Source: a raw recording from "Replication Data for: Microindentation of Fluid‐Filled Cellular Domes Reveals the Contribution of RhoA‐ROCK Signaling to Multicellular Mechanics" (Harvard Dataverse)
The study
The authors use cultured cell monolayers that form fluid-filled domes, where the sheet lifts off the dish, and indent them with a micro-tensiometer to examine RhoA-ROCK control of multicellular mechanics. Cell type and species are not stated; a lab sheet suggests iPSC-derived choroid-plexus-like epithelium (inferred).

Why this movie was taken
It is one recording from a permeability assay with 4 kDa dextran, in which nine fields were each recorded twice at '0hr' and twice at '2hr' of Rho activation, with no untreated time-matched control. This is field 9, first run, labelled as before Rho activation. Live monolayer, top view, one confocal plane, 4x/0.2 NA, 3.04 µm/pixel (field 3.1 mm wide). Grey is 488 nm-excited fluorescence, inferred to be dextran; darker areas then have less dye in the optical section. There is no recorded cell label, domes are not annotated, and bright specks are unidentified. 8 frames, 78 s apart, 0 to 546 s. Dextran and drug addition times are not recorded; no stimulus is recorded during the movie. Contrast is fixed within the movie, with the brightest specks clipped, so brightness cannot be compared between movies. A very weak 561 nm channel is omitted.

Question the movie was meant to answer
Before Rho activation, how is the fluorescence distributed across the monolayer, and does it change over about 9 min?

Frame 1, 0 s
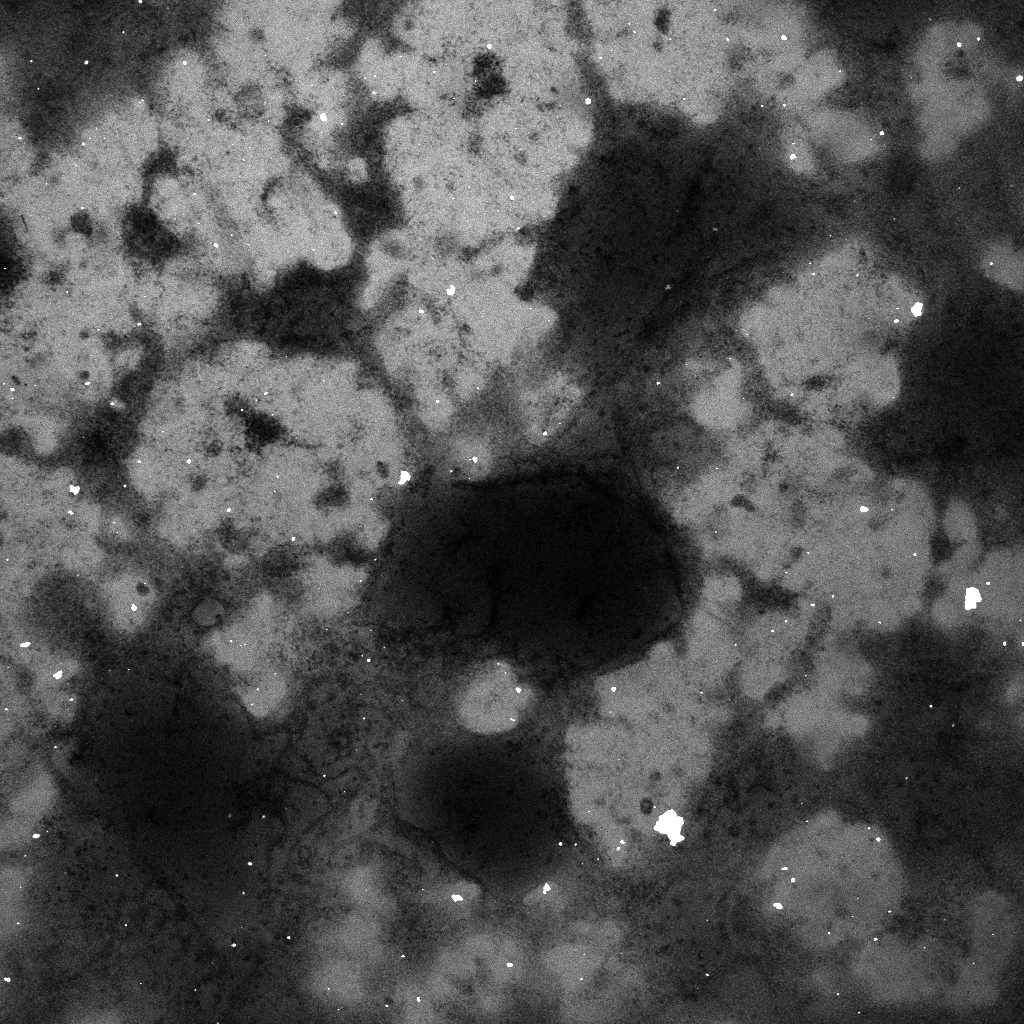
This is a living epithelial sheet, possibly choroid-plexus-like, whose cells separate the medium above from the fluid beneath. In dome-forming epithelia generally, cells pump fluid from the apical to the basal side, and the trapped fluid lifts the sheet while actomyosin tension resists the stretch [PMC10690596]; tight junctions limit backflow. Choroid plexus normally secretes the other way, driven by apical sodium pumps [PMC5508927], so if this is that tissue, what fills its domes is an open question. RhoA-ROCK signalling raises tension, and too much can strain or open junctions. The assay asks whether 4 kDa dextran, small enough to slip through leaky junctions, crosses the sheet; this recording is labelled as preceding Rho activation.

The dye, if the signal is dextran, is already distributed very unevenly. Lobed, dye-rich territories, hundreds of micrometres across and so spanning many cells, adjoin dimmer ground. The darkest areas include a smooth-edged oval nearly 1 mm wide and a rounder one about 0.5 mm wide. These are probably domes whose cells and fluid displace or exclude dye from this plane, though thick or folded tissue could do the same. The dye-rich territories could be medium over low-lying sheet or dye pooled beneath it; one plane cannot separate these. Because dye-addition time is unknown, this pattern alone shows neither an intact nor a leaky barrier. Whether the dark areas fill in later frames will be more informative.

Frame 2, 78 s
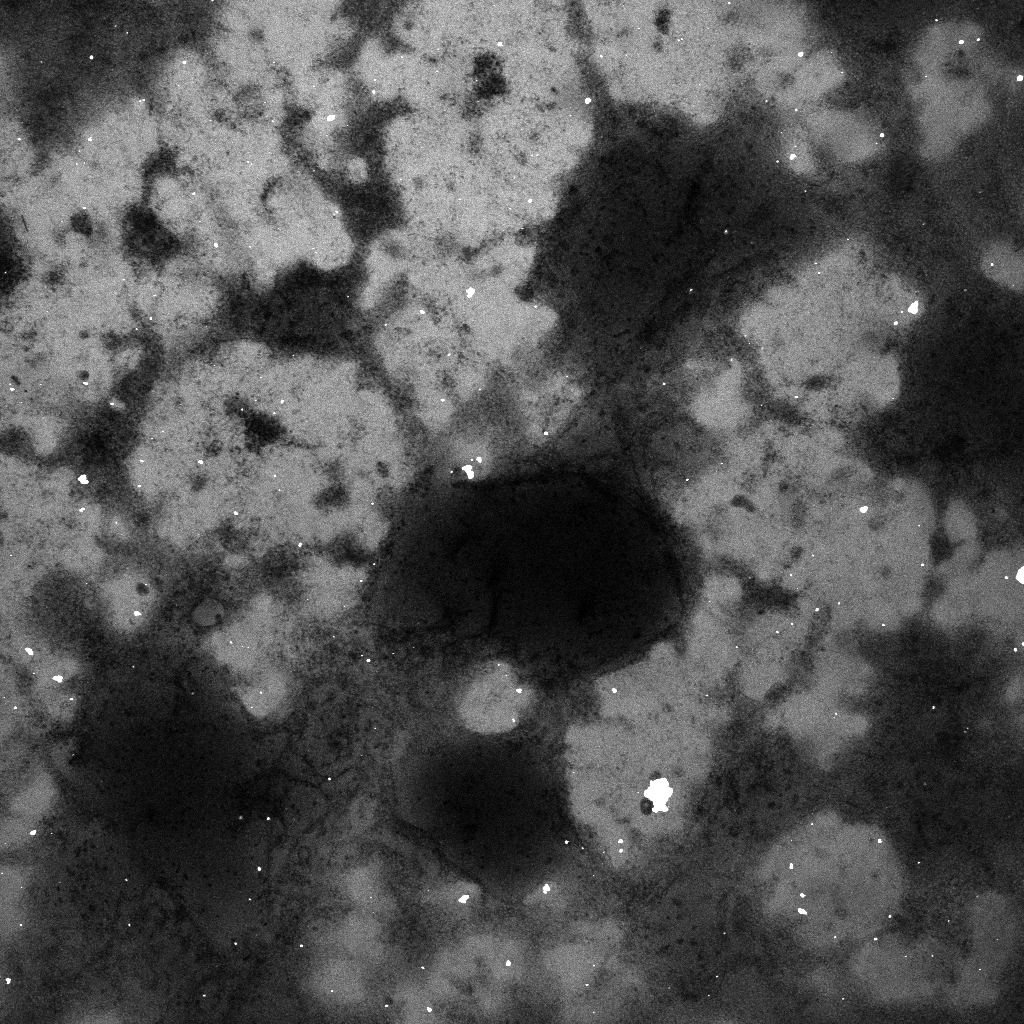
The sheet and the dye pattern around it hold steady over this interval, while loose material moves through the fluid. The lobed territories keep their outlines, and the presumed domes neither fill with dye nor visibly swell or collapse. That stability is informative: a 4 kDa dextran in open water should diffuse roughly 150 µm in 78 s (from a diffusion coefficient near 1.5 × 10⁻⁶ cm²/s [PMC3821608]), so these edges are probably maintained by tissue, either as a barrier or simply as cell volume displacing dye. A steady pattern cannot tell which, so it does not yet show that the junctions are tight.

The largest bright clump travels about 100 µm and turns, partly overlapping a small dark body that stays put, and a second, smaller clump moves about 160 µm toward the edge of the field. At over 1 µm/s, both are far too fast for typical epithelial crawling. The mobile small specks mostly share a slower drift of about 20–45 µm toward one side, and the largest clump heads against it; about a third of specks stay fixed, which argues against whole-dish drift. The mobile ones are probably debris or dye aggregates carried by local currents that differ from place to place or with height, and the fixed ones stuck to cells. Thermal convection could drive the flow; beating cilia are possible if this is choroid-plexus-like tissue, but none are visible.

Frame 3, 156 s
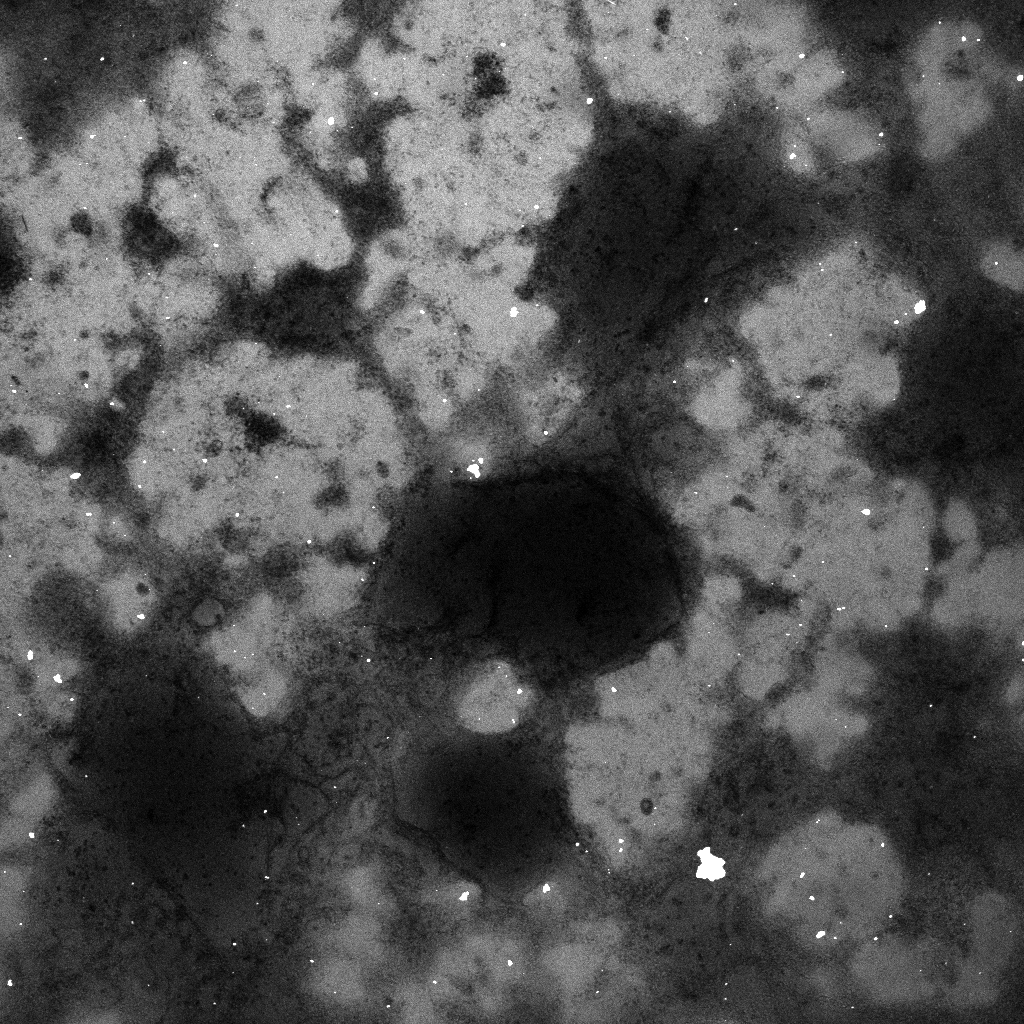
The epithelium again holds its shape and its dye pattern: the lobed territories keep their outlines, and the presumed domes neither fill nor visibly swell or collapse. Fluorescence rises by roughly 3% in domes and dye-rich territories alike, and other fields of the dish rise with it, so this reflects the lamp, detector or shared bath and not dye entering the domes. The relative distribution is therefore steady over about 2.5 min, although exchange too slow or too balanced to see remains possible.

The fluid keeps moving. The large clump, roughly 90 µm across, turns back and travels about 270 µm, averaging over 3 µm/s, well above its earlier speed. It now lies over dim ground beyond its dye-rich territory, whose edge is undisturbed. The clump therefore probably rides in open medium above the sheet, so that edge is no wall at its height. This still leaves open whether the dye-rich areas lie above or below the cells. Most mobile small specks keep drifting toward one side at different speeds while a nearby pair stays fixed, consistent with an uneven current of unknown origin.

The clump's departure fully exposes the fixed dark body, about 40–50 µm wide with a paler centre, perhaps a small cell cluster or blister attached to the sheet.

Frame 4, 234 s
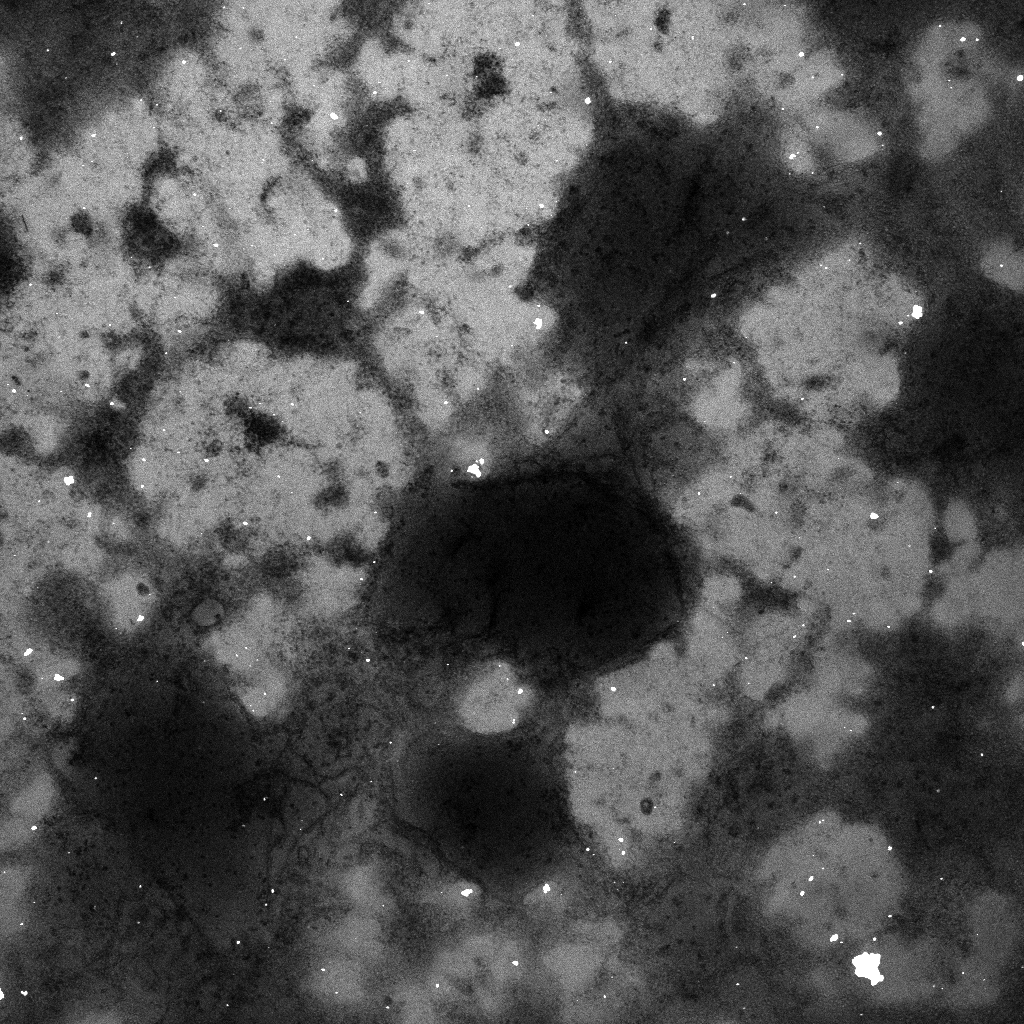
The epithelium again holds both its shape and its dye pattern. The presumed domes keep their edges and show no filling, swelling or collapse, so any net dextran exchange or pumping-driven volume change over nearly 4 min is below what this view resolves.

The fluid compartment is what changes: the clump travels about 570 µm, averaging roughly 7 µm/s, its third and fastest step. It ends beyond the rounded dye-rich territory, whose outline is undisturbed, which strengthens the case that the clump is loose in open medium. Specks nearer the sheet's features shift only tens of micrometres or less, and two over that rounded territory appear to move in opposite directions, less than 100 µm apart. One uniform current does not explain this. Slower fluid near the cells, loose tethering, or specks beneath the sheet could. Convection remains the simplest driver; cilia are a guess.

The ring-like dark body and its adjacent speck stay put, supporting attachment to the sheet.

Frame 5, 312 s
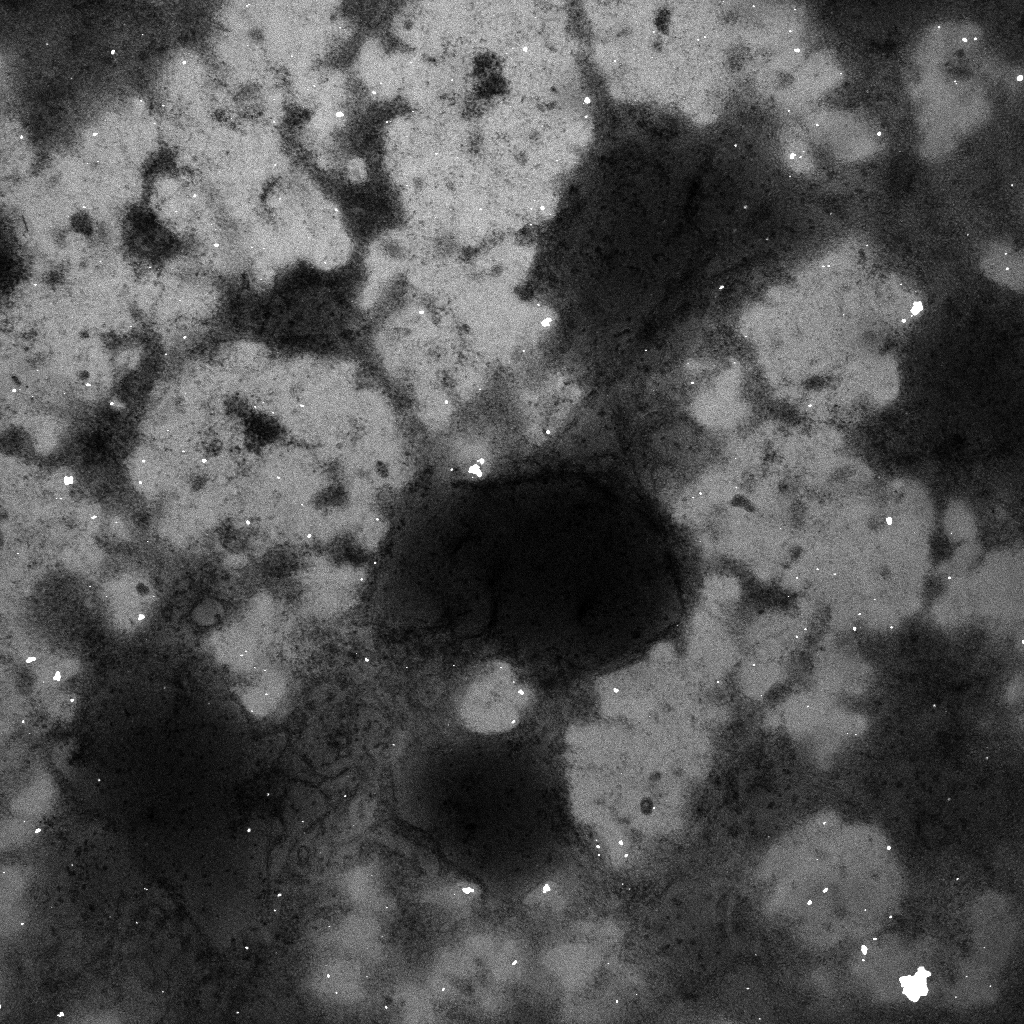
The epithelium still holds its shape and dye pattern just past 5 min. The presumed domes keep their margins, with no visible filling, swelling or collapse, and the lobed territories keep theirs. Domes and dye-rich areas dim together by about 1–2%, as do other fields of the dish, so the dimming does not come from this sheet. Any net dextran leak or pumping-driven volume change therefore remains below what this view resolves, but steady edges still do not prove tight junctions.

The large clump slows, travelling only about 150 µm, roughly 2 µm/s against 7 before. The current beneath it does not visibly weaken: smaller specks over both dye-rich and dim ground mostly shift about 20–50 µm toward the same side at much the same pace as before, while the ring-like body and some specks hardly move. The clump has probably reached slower fluid, perhaps by sinking closer to the cells, where drag at the surface slows the flow. A shared drift past fixed tissue fits a broad current, probably convection or settling after handling, better than local ciliary beating, though it cannot exclude cilia.

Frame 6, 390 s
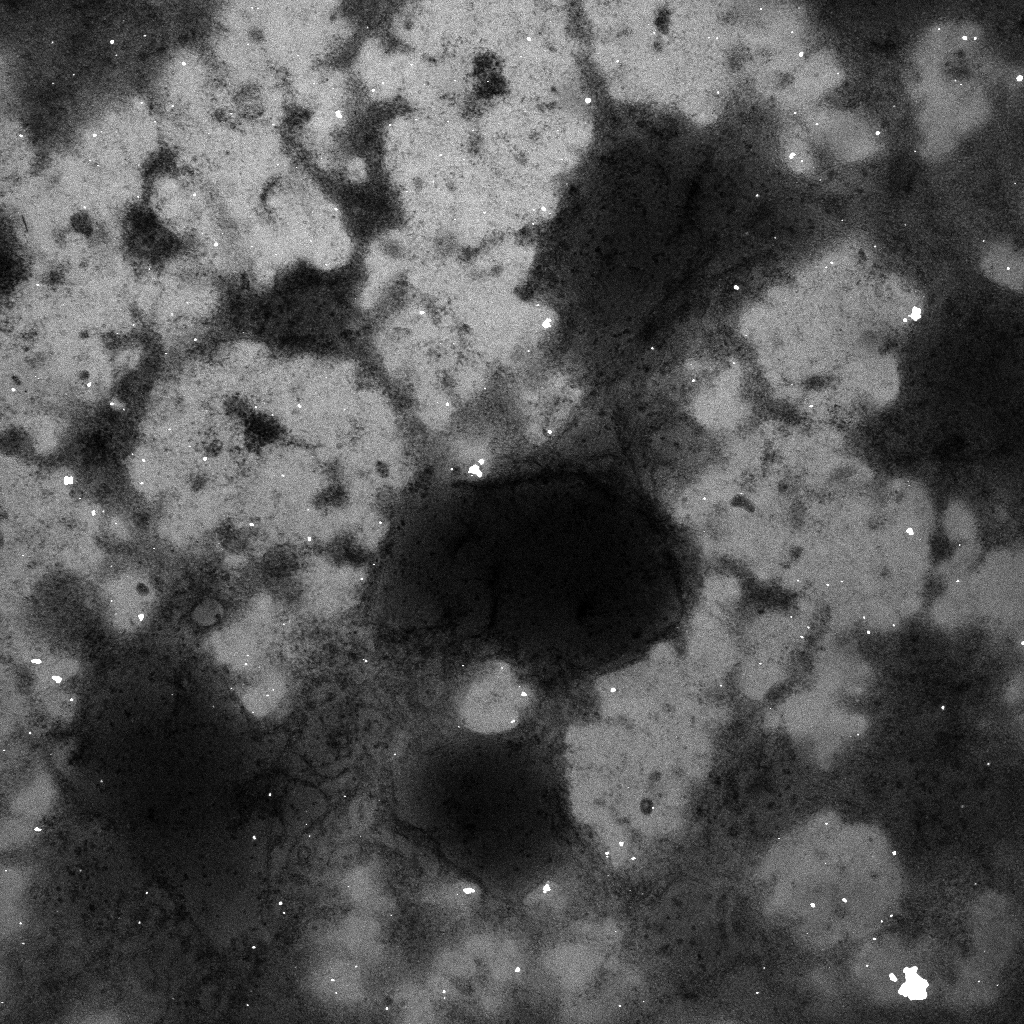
The epithelium again holds its shape and dye pattern at 6.5 min. The presumed domes neither fill, swell nor collapse, and the gaps and edges of the dye-rich territories stay put, so net dextran exchange remains unresolved, with the usual caveat that steadiness does not prove tight junctions.

The large clump has nearly stopped, shifting no more than about 10 µm but turning by roughly 45°. A small speck, separate from the clump since the start, meanwhile drifts in beside it, covering about 120 µm, and most other mobile specks keep drifting in one shared direction by roughly 20–70 µm (under 1 µm/s). The current therefore persists around the clump while it pivots almost in place, so it has probably caught on the sheet at one point, though a local stagnant patch or eddy is possible.

Many specks over the dye-rich tissue barely move, and the ring-like body stays fixed, consistent with attachment to a still sheet.

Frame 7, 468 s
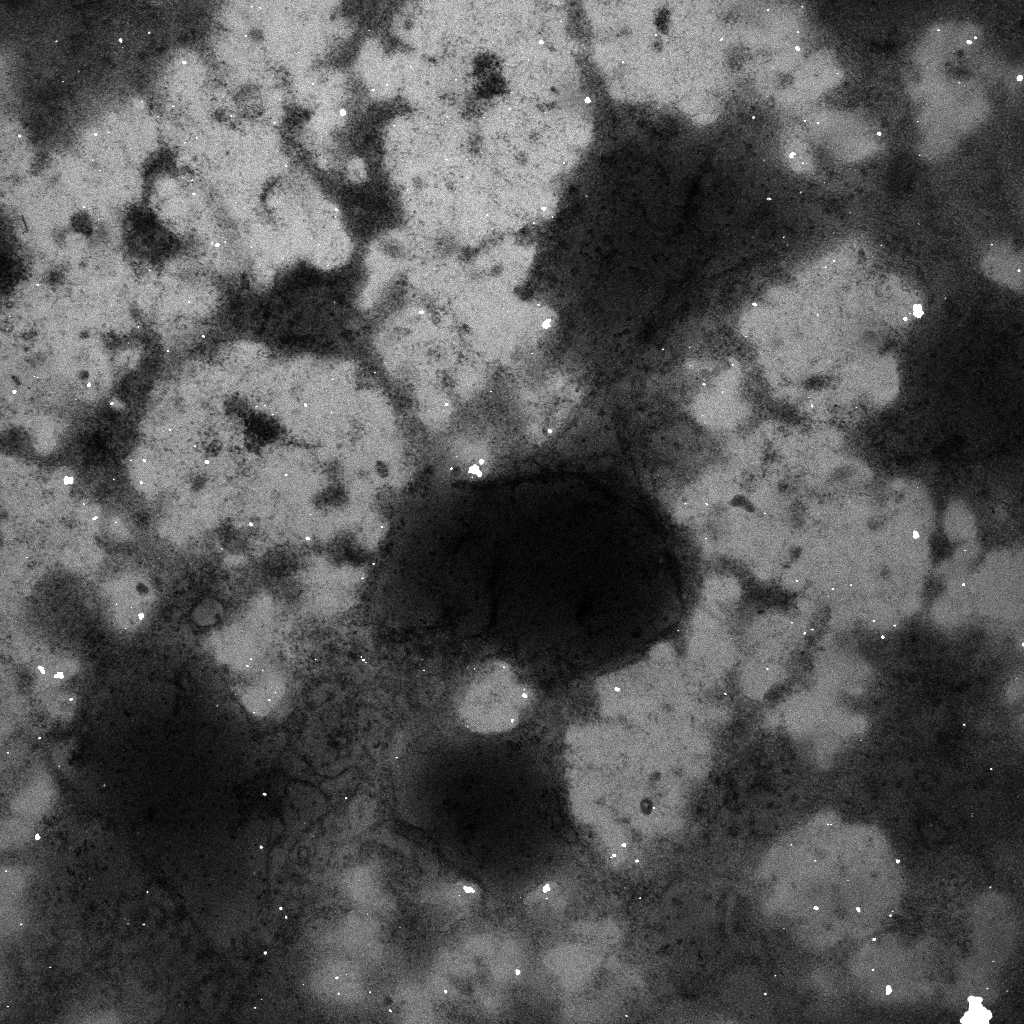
The epithelium holds its shape and dye pattern at nearly 8 min. The presumed domes keep their margins without visible filling, swelling or collapse, and the lobed territories keep theirs. The whole field brightens by 1–3%, again in step with other fields of the dish, so net dextran exchange is still unresolved.

The large clump moves again, by at least about 200 µm (roughly 2.5 µm/s), until the field edge cuts it off. Its stop was therefore temporary, as a weak attachment breaking or a local lull would produce, though a gap of 78 s hides how. The small speck that had drifted up beside it does not follow but continues separately, by about 40 µm, so the two were probably never joined.

Several smaller specks drift about 20–70 µm in broadly the same direction as the clump, consistent with a continuing, uneven current over the sheet. The ring-like body and several bright clusters hardly move, so the drift is in loose material and the tissue beneath remains still.

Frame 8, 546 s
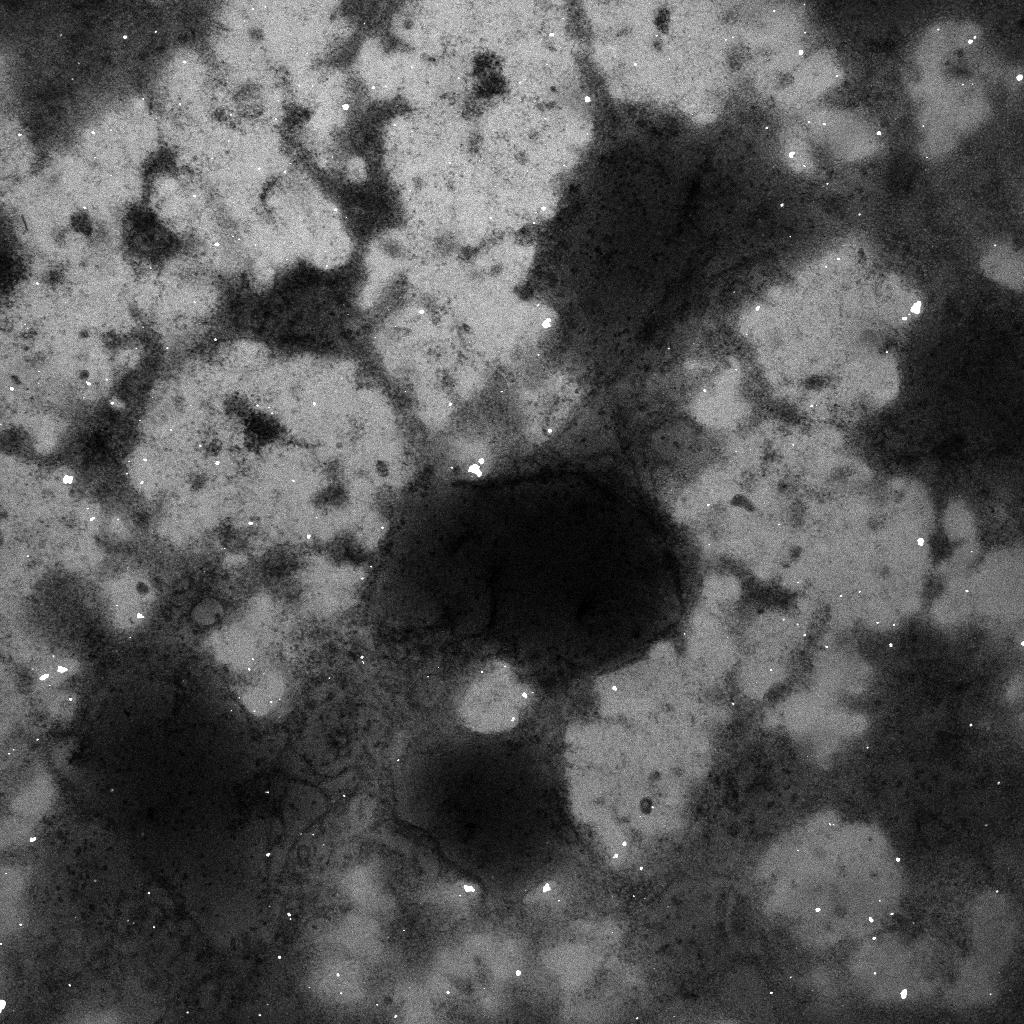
The epithelium ends the recording as it began. The presumed domes neither fill, swell nor collapse: the large oval's area differs from its starting value by no more than about 1%, and the lobed dye-rich territories keep their margins. Freely diffusing 4 kDa dextran could spread a few hundred micrometres in 9 min, so the unchanged edges support a pattern maintained by tissue, either as a barrier or as cell volume displacing dye from this plane.

The fluid still carries loose material. The large clump has left the field, and several specks drift about 20–50 µm, well under 1 µm/s, while the ring-like body and bright clusters stay essentially fixed. Much of the drift keeps its earlier direction, but a few specks differ, again fitting an uneven current over still tissue.

Before Rho activation, then, the fluorescence is patchy and its pattern steady at this resolution. The field is about 6% brighter than at the start, but domes and dye-rich areas rise nearly in proportion and other fields follow the same course, so the rise is not evidence of dye crossing this sheet. That gives a short baseline but no permeability value: slow leakage, balanced exchange or equilibrium reached before recording would all look alike.

